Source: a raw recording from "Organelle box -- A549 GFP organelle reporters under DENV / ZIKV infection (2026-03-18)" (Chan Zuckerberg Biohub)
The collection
Live A549 human lung adenocarcinoma cells, each well carrying one of six GFP-tagged organelle markers, are imaged in 3D on a spinning-disk confocal under four conditions: two uninfected replicate wells, Dengue virus and Zika virus. It allows organelles and cell shape to be compared over time with and without infection. With this marker there are 16 uninfected fields, 9 Dengue and 8 Zika.

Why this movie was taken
It is one uninfected control field, from well B5; nobody chose it for what it shows. Left: GFP-tagged ATP1B3, a plasma membrane marker, as the archive's maximum projection, which may not span the cells' whole depth (reduced in size, gamma 0.7; the brightest parts can saturate). Right: label-free phase, reconstructed from brightfield, one plane of the same field. Virtual-stain channels are not shown, and no channel reports infection. There are only 4 frames, at 0, 6, 12 and 18 h after the first; filming began a few hours after virus was added to the infected wells. Scale 0.353 µm per pixel. Cells can move, divide or detach unseen between frames. Bleaching, drift and focus are not corrected. Fields of one well may overlap and are not independent replicates.

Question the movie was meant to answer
Without virus, do the distribution and brightness of GFP-tagged ATP1B3, and the number, shape and arrangement of the cells, change over 18 h, and if so how?

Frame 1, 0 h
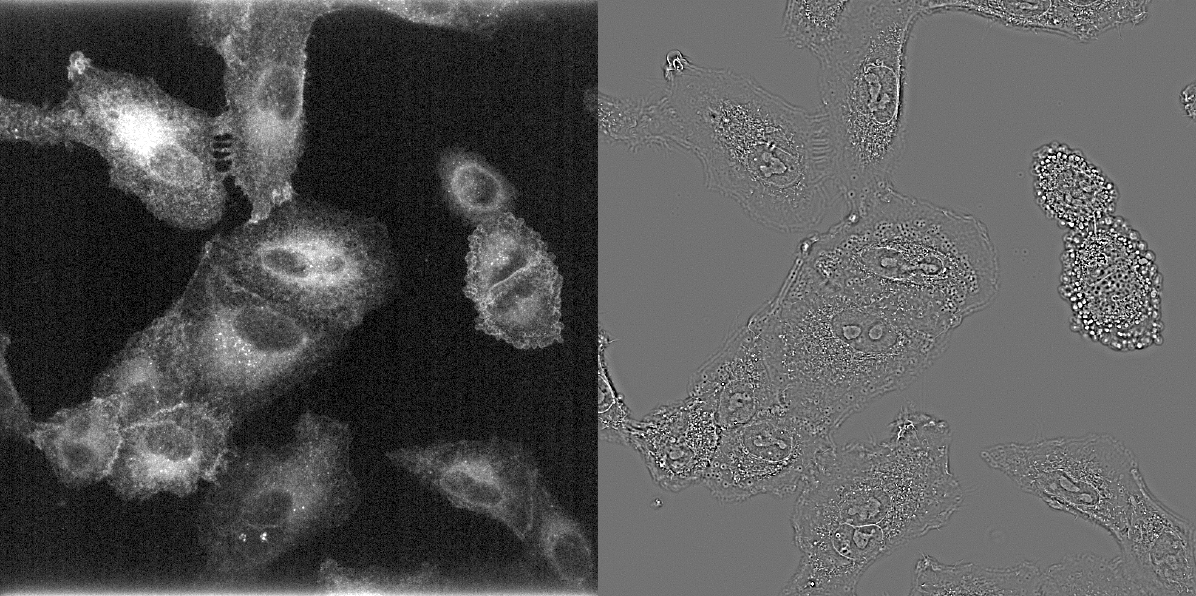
These A549 cells are lung adenocarcinoma epithelial cells carrying GFP-tagged ATP1B3, the β3 subunit of the Na⁺/K⁺-ATPase. From other work, the β subunit joins a catalytic α subunit in the ER, and the complex travels through the Golgi to the surface, where it exports sodium and imports potassium; endocytosis returns some of it inside. The marker can therefore outline the cell and also reveal its secretory and endocytic stores. This uninfected field tests how much that distribution, and the cells themselves, change over 18 h without virus.

The culture is now sparse, with spread cells joined in islands and bare substrate between them. ATP1B3 lies across the cell surfaces, at ruffled edges and along some cell-cell contacts. Signal around the nuclei probably includes ER and nuclear envelope, the intense patch beside one nucleus may be Golgi or thicker cytoplasm, and the puncta in a neighbour are probably endosomes or lysosomes. Expression differs between cells. Two upper cells are linked by several parallel membrane bridges, suggesting a contact that is forming or pulling apart. A separate cluster is compact, with a sharp ATP1B3-rich border between two cells and a beaded, granular periphery in phase, perhaps blebbing or poor spreading; one frame cannot say whether they are stressed or recently divided.

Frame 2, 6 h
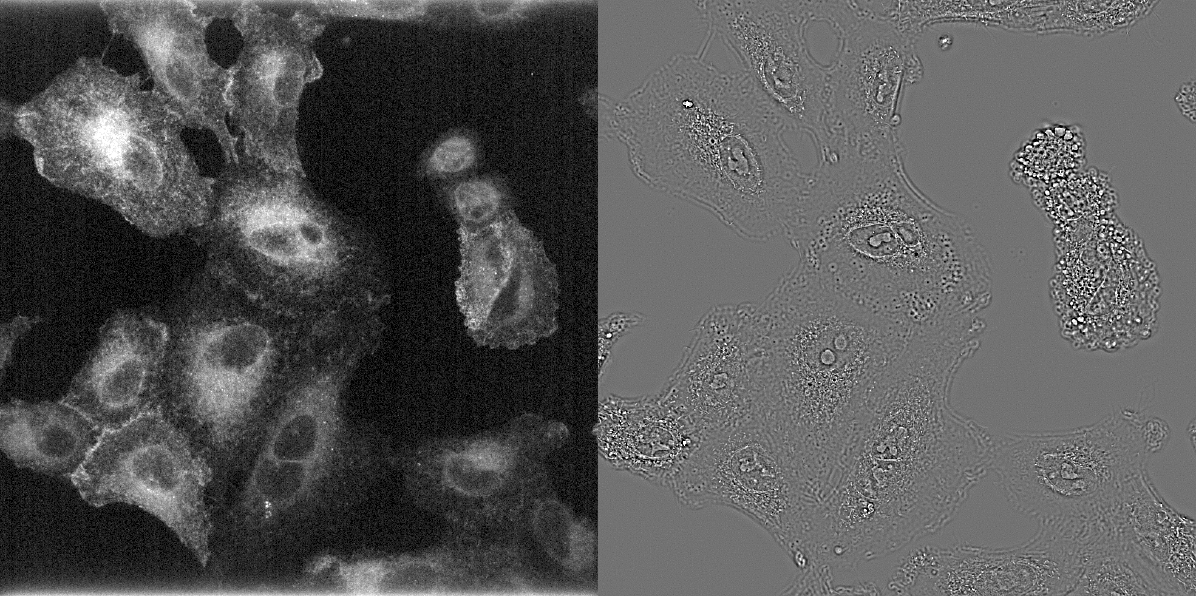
The cells have kept moving and spreading, so they now cover roughly two thirds of the field instead of a little over half, while ATP1B3 stays on surfaces, at junctions and around nuclei. The parallel bridges are gone; a second cell now lies beside the upper elongated one, meeting it along a ragged ATP1B3-rich border with open gaps. It more likely moved in from above, where part of a cell was already in view at 0 h, although a daughter is not excluded.

The lower cell has migrated up into the island with two similar nuclei pressed together. Phase already showed both at 0 h, so they do not come from a division in this interval; it is probably a binucleate cell, or a pair with an indistinct border. In the compact cluster, two small cells now sit where one did, so division is likely though unseen. The cluster persists and its lower pair has become less beaded, which argues against that pair dying; the two small cells remain strongly granular.

The intense patch has stayed beside the same nucleus as that cell spread, favouring a lasting structure such as Golgi or a thick region. The puncta in the large-nucleus cell of the island are fewer, perhaps because endosomal or lysosomal cargo turned over, or because focus shifted locally; the bright puncta of the two-nucleus cell have persisted.

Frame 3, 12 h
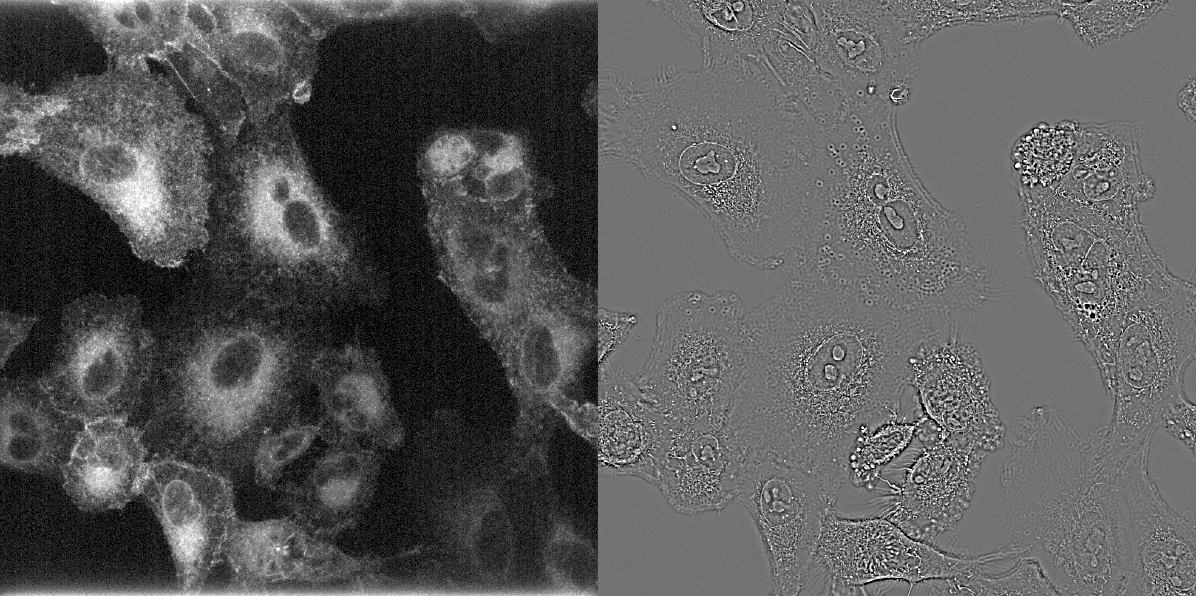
The island keeps spreading over bare substrate and turning over its contacts, with no shared change in ATP1B3 brightness; cells now cover about three quarters of the field. In the large upper cell, the intense patch now lies on the opposite side of the nucleus, behind a new lobe with an ATP1B3-rich edge. This could be Golgi repositioning toward the advancing edge, as in other migrating cells, or thick cytoplasm redistributing as the nucleus moves. The adjoining cell retains a small dark body beside its main nucleus; phase gives it an outline and a nucleolus-like spot, so it is best read as a small second nucleus.

Where the spread two-nucleus cell lay, three compact, granular cells now sit, with fine retraction fibres beside them. Three daughters of a binucleate cell would fit, since tripolar division is known in such cells (PMC5355243), but arrivals cannot be excluded.

Just below them, a contracted cell shows no clear intact nucleus. Short rods radiate in phase around a bright ATP1B3 focus, so this cell is probably in early mitosis: chromosomes can form such a rosette in prometaphase (PMC5832872), and endosomes can gather at spindle poles (PMC6163544). Radially arranged organelles are the alternative.

The formerly compact cluster has partly spread and joined a neighbouring cell, supporting viability there; its top cell remains rounded and beaded, so stress or early death stays possible for that one.

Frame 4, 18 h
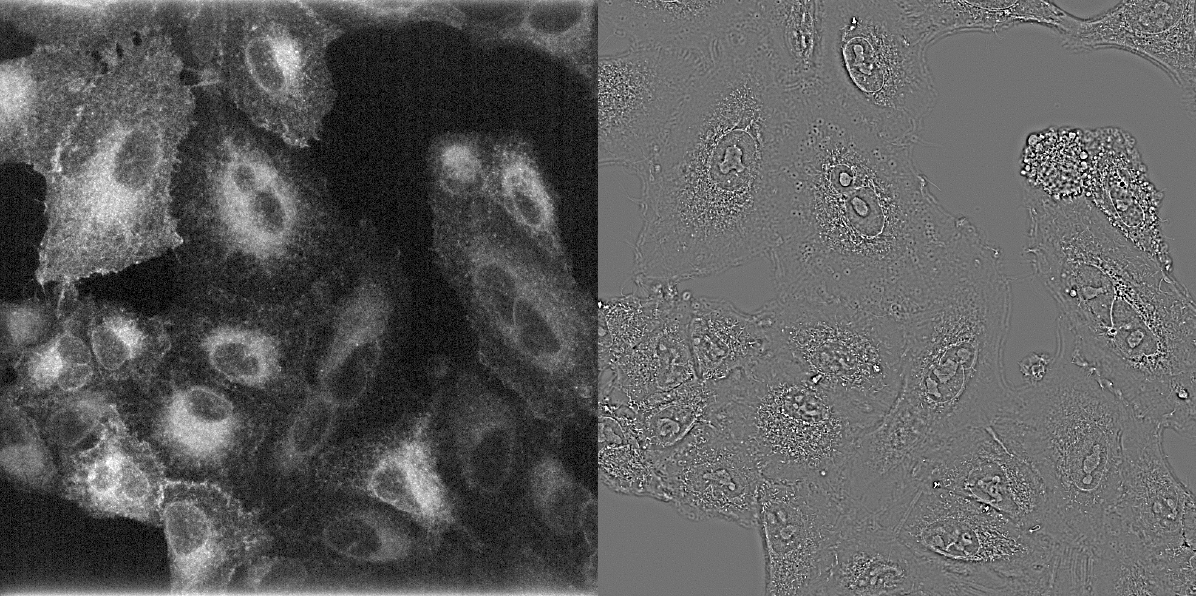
The island is filling in, probably through division and migration together, and cells now cover well over four fifths of the field. Where one broadly spread cell with a single large nucleus lay, two smaller nuclei now sit, each with its own perinuclear ATP1B3; they may be daughters, though an arrival is possible. More nuclei also crowd the cells to their left. The compact, granular trio has given way to flatter cells, as expected if they were daughters respreading, and thin cytoplasm covers more of the substrate beside them. Below them, the cell with the radial array can no longer be recognised and the cells in that area have clear nuclei, which fits a mitosis that finished, although nothing links the cells one to one.

The large upper cell has extended toward the lower group, with ATP1B3-rich corners and thin processes reaching toward it. Its juxtanuclear signal is now more diffuse, with a peak about a fifth lower than at 12 h, as would follow if thick cytoplasm flattened with spreading or a Golgi dispersed; this weakens the case for a compact Golgi there. Its neighbour keeps its small second nucleus, little changed in size and still with one nucleolus-like spot.

The beaded cell remains attached and an adjoining cell is now granular too, so local stress stays possible. ATP1B3 shows no shared brightening or dimming, only cell-to-cell variation.

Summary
ATP1B3 helps the Na⁺/K⁺-ATPase reach the cell surface, so the GFP marker shows the membrane together with, probably, secretory and endocytic stores. These uninfected epithelial cells kept the same broad pattern while spreading and rearranging themselves. At 0 h, spread islands were separated by bare substrate, with ATP1B3 at surfaces, ruffles, contacts and around nuclei, and a compact, granular cluster sat apart. By 6 h, cells had migrated and changed partners: the parallel bridges between two upper cells had gone, and the compact cluster had an additional small cell. By 12 h, part of that cluster had spread and joined a neighbour, three compact cells with nearby retraction fibres lay where a spread two-nucleus cell had been, and a cell below them was probably in early mitosis. By 18 h, flatter cells had replaced that trio, smaller nuclei crowded the lower left, and the large upper cell had extended toward the lower group. Division and migration probably both contributed, but no division was followed from start to finish and the paths between frames were not seen.

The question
Largely yes for the cells, and no clear change for the marker. ATP1B3 kept its surface, junctional and perinuclear distribution in all four frames, and its mean brightness over cell-covered area stayed within about 10% of the 0 h value, without a trend. Individual cells did change: the brightest juxtanuclear patch faded by at least a quarter as its cell spread. Expression varied widely between cells, and uncorrected bleaching or focus and saturation in the brightest parts could hide modest changes. Cells covered roughly 57, 68, 75 and 85% of the field at 0, 6, 12 and 18 h, with bare substrate lost in both halves; the extra nuclei are most evident in the lower half. The 6 and 12 h frames show changing contacts, compaction and respreading. Divisions cannot be separated from arrivals at 6 h intervals. Two other uninfected fields also filled in, to different extents. This field gives a baseline example, not a population rate or a comparison with infection.

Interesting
1. The central cell appears to keep two unequal nuclei through 18 h without visibly dividing. The lower cell has two similar nuclei at 0 and 6 h, and three compact cells lie there at 12 h. Both could be binucleate after failed cytokinesis, the lower one then dividing three ways; the central cell could instead have had a misshapen nucleus early on. Persistence in the central cell is fairly certain, the rest is not; DNA staining, 3D stacks and frequent imaging would test it.

2. In the formerly compact cluster, a sharp ATP1B3 border separates two nuclei at 0 h, but two neighbouring nuclei at 12 and 18 h have only a faint one. The junction may have flattened, or the cells fused; identity is uncertain, so fusion is a weak guess. Tracking with E-cadherin labelling and a two-colour cytoplasm mix would test it.

3. Parallel bridges separated by gaps join upper cells at 0 h, and a similar row of gaps edges the large upper cell at 18 h. Contacts may zip or unzip through spaced adhesions. The pattern is clear, its direction unknown; minute-scale imaging of actin and E-cadherin would tell.

4. At 12 h one cell without a clear nucleus has rods radiating around a bright ATP1B3 focus. It may be a prometaphase rosette with ATP1B3-bearing endosomes gathered at a spindle pole. The radial pattern is clear, its identity only probable; DNA and centrosome labels would decide.

